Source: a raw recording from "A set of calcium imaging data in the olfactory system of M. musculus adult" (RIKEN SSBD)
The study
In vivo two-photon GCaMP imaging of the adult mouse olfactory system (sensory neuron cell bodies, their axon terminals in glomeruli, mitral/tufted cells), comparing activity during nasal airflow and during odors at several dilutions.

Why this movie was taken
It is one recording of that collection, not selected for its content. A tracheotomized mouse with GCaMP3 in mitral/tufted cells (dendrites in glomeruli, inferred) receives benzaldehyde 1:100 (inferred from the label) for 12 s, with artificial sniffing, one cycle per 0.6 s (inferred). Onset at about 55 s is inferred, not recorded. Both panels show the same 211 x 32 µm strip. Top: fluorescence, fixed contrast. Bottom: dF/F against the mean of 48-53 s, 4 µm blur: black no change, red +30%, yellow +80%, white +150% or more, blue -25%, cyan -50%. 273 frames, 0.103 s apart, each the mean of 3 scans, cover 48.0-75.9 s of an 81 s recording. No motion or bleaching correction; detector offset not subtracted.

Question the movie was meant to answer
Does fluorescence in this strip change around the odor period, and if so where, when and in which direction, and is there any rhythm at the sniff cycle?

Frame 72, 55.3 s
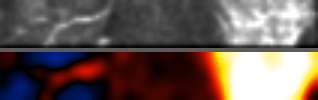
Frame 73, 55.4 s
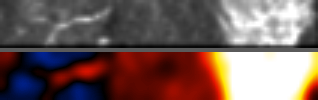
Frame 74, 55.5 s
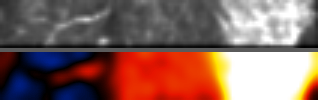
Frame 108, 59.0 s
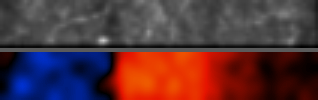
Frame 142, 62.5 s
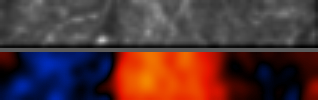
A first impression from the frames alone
Odor silences the airflow rhythm within one sniff, before the mean signal sinks. The tangle follows airflow at about 7% either side of its mean before the odor. The peak due near 55.4 s is missing while the far glomerulus is already saturating the display and the middle zone is only starting to rise. The mean then falls to about 12% below baseline by 57.5 s and the rhythm shrinks to 1-2%. Loss of modulation comes first and the lower mean follows, as expected if drive is cut within a sniff and indicator calcium then drains. Inference: fast lateral inhibition from the far glomerulus, or benzaldehyde directly inhibiting the tangle's airflow-sensitive receptor neurons. The second would make odor antagonism of an airflow response visible at one glomerulus.

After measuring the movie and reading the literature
Odor stops one glomerulus following airflow
In one mouse's smell center, a patch of nerve cell branches that brightens with every puff of air misses its next beat when an odor, thought to be benzaldehyde, arrives, and sinks below its resting level until the odor ends; this was seen in all four recordings of that one spot.

What cannot be tested comes first. There is no blank valve trial, other odor, dilution, sensory-terminal recording or blocker, so the cause of the suppression is inference. Everything counted is one glomerulus in four repeat trials, presumably one mouse.

Before odor, the tangle brightens with each artificial sniff at 1.67 Hz, amplitude 8.7-10.5%. When the far glomerulus ignites, the tangle's next peak fails in 4 of 4 trials: the rise where it was due is 1.0-2.0%, while the smallest of 41 pre-odor beats is 9.2%. Over the next two seconds amplitude is 1.5-1.8%. It is at least halved in 113 of 116 small blocks across trials. A half-size rhythm added back is mostly visible, a quarter-size one is not, so this is a strong cut, not proven silence.

Could handling of the data produce it? Frames average three scans, 0.103 s apart, about six per sniff, enough to show the rhythm before and after. Fixed contrast does not saturate the tangle. A fixed baseline affects percentages, not presence of beats. The excerpt hides the first 48 s, and peaks were already declining before odor in trials 17 and 19. The color map's 4 µm blur was avoided. Scatter from the middle zone, which oscillates at a different phase, might cancel a rhythm, but columns far from it lose it equally. Airflow did not stop: the middle zone oscillates 18-24% at the same time.

The claimed sequence is weakened. In process-distant pixels 45-66% of the fall in mean falls within the first cycle; the remaining tail is slower than simple indicator drain predicts and partly glow from the process.

The suppression stays near -18% at four seconds while the far glomerulus is mostly recovered (+2 to +19%), partly relents, and ends with a jump at 12.2-12.4 s in every trial. It follows odor presence better than far activity. The later rebound rhythm is no larger than baseline relative to its raised mean. Loss of sensory input and inhibition from the middle or unseen glomeruli remain about equally likely.

The nearest paper opened, PMC8059884, shows suppressive M/T responses usually accompany reduced glutamate input; suppression of ongoing M/T activity under artificial inhalation is known (PMC6597857). What remains new is a sniff-resolved example of an airflow-following glomerulus cut off by the next sniff. The probable source paper, Iwata et al. 2017, was not readable and may already show it. Odor antagonism of a mechanical response is possible, 0.2.

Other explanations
1. Inhibition from the FAR glomerulus. For: it rises 0.2-0.3 s after the last tangle peak and before the missed one in 4 of 4. Against as sustaining cause: +2 to +19% at 4 s while the tangle is at -18 to -19%, and -9 to +5% at 8 s while the tangle is still -4 to -15%. Slow inhibition could outlast it. As a starter plausible; as sole cause about 0.1.
2. Inhibition from the MIDDLE zone or unimaged glomeruli. For: the middle zone is sniff-locked during odor and loses that rhythm after it, when the tangle rebounds; it passes +12% 0.2-0.4 s after far onset, about when the missed peak was due. Against: its mean stays near +100% after odor while the tangle is above baseline. About 0.35.
3. Airflow or valve change. Against: the middle zone oscillates 18-24% at the sniff frequency at that moment, so flow continued. A weaker flow is not excluded without blanks. About 0.05.
4. Scattered light from the middle zone cancelling the rhythm. The middle rhythm runs about 120-130 degrees from the tangle's pre-odor phase, so partial cancelling was possible. Tested: columns under 40, far from it, lose the rhythm equally (8.5-12.1% to 1.3-1.5%), and the residual correlation with the middle zone is weak (-0.33, 0.04, -0.16, -0.18). About 0.02.
5. Glow from the excited process. It adds light, so cannot create the drop; it does slow the mean in nearby pixels (first cycle -4 to -7% at 3-7 px, -11 to -16% at 11-16 px).
6. Motion or focus: jitter 0.02-0.11 px SD before, 0.03-0.20 px after. Lateral motion unlikely; a focus shift was not measured directly. About 0.02.
7. "Drain" of indicator explains the lag: came out against. A single decay fitting the rhythm (tau about 0.25-0.4 s) predicts 88-96% of the fall by cycle 2; observed 61-81%.

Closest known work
NEAREST OPENED: PMC8059884 (opened, passages): M/T glomeruli with glutamate and calcium imaged together; odor-suppressed calcium usually accompanies glutamate below baseline, attributed to reduced drive. Same: odor suppression of a glomerular M/T signal. Left as new: only a sniff-resolved example in which a clean-air rhythm fails at the next sniff, with partial return and odor-end rebound, in one glomerulus.
PMC6597857 (opened, passages): artificial inhalation; cites suppression of ongoing activity in about a third of MTCs in earlier work, more at 2 Hz inhalation (Economo 2016). Differs: single cells, 0.25 Hz.
PMC7378796 (opened, passages): baseline sniff locking and odor-evoked inhalation-linked hyperpolarization in putative TCs. Differs: no glomerular rhythm loss in the passages read.
PMC11908152 (opened, passages): M/T glomeruli suppressed by an odor set including benzaldehyde. Differs: awake; no loss of a sniff rhythm in passages read.
PMC7335155 (opened, passages): OSN mixture antagonism and inhibitory responses. Differs: odor against odor.
PMC3027679 (opened, passages): airflow-driven M/T patterns in rat. Differs: spikes and LFP.
PMC5719977 (opened): no match for rebound. Economo 2016 (PMC6474342, not open), Inagaki 2020 and Iwata 2017 were not read, so prior report is not excluded.

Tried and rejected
Saturation in the tangle and repeated frames: rejected. A chance weak beat: 0 of 41 pre-odor beats has a rise as small. Lost airflow: unlikely. Scatter from the middle zone: rejected as main cause. Single-exponential fits from the last peak mix sniff decay and tail (tau 0.6-1.7 s) and are not used.
Measurements against my reading: the clear mean drop inside the first cycle; declining pre-odor peaks in 17 and 19; only 94 of 116 blocks pass the first-cycle test and a quarter-size rhythm would be missed; the far glomerulus not silent at 4 s in 18 and 19; post-odor rhythm is larger in 4 of 4 at 17-20.7 s, but relative to the raised mean it equals baseline (9.2-10.7% against 9.4-10.5%), so no enhanced rhythm is claimed.
Literature searches found only related work.

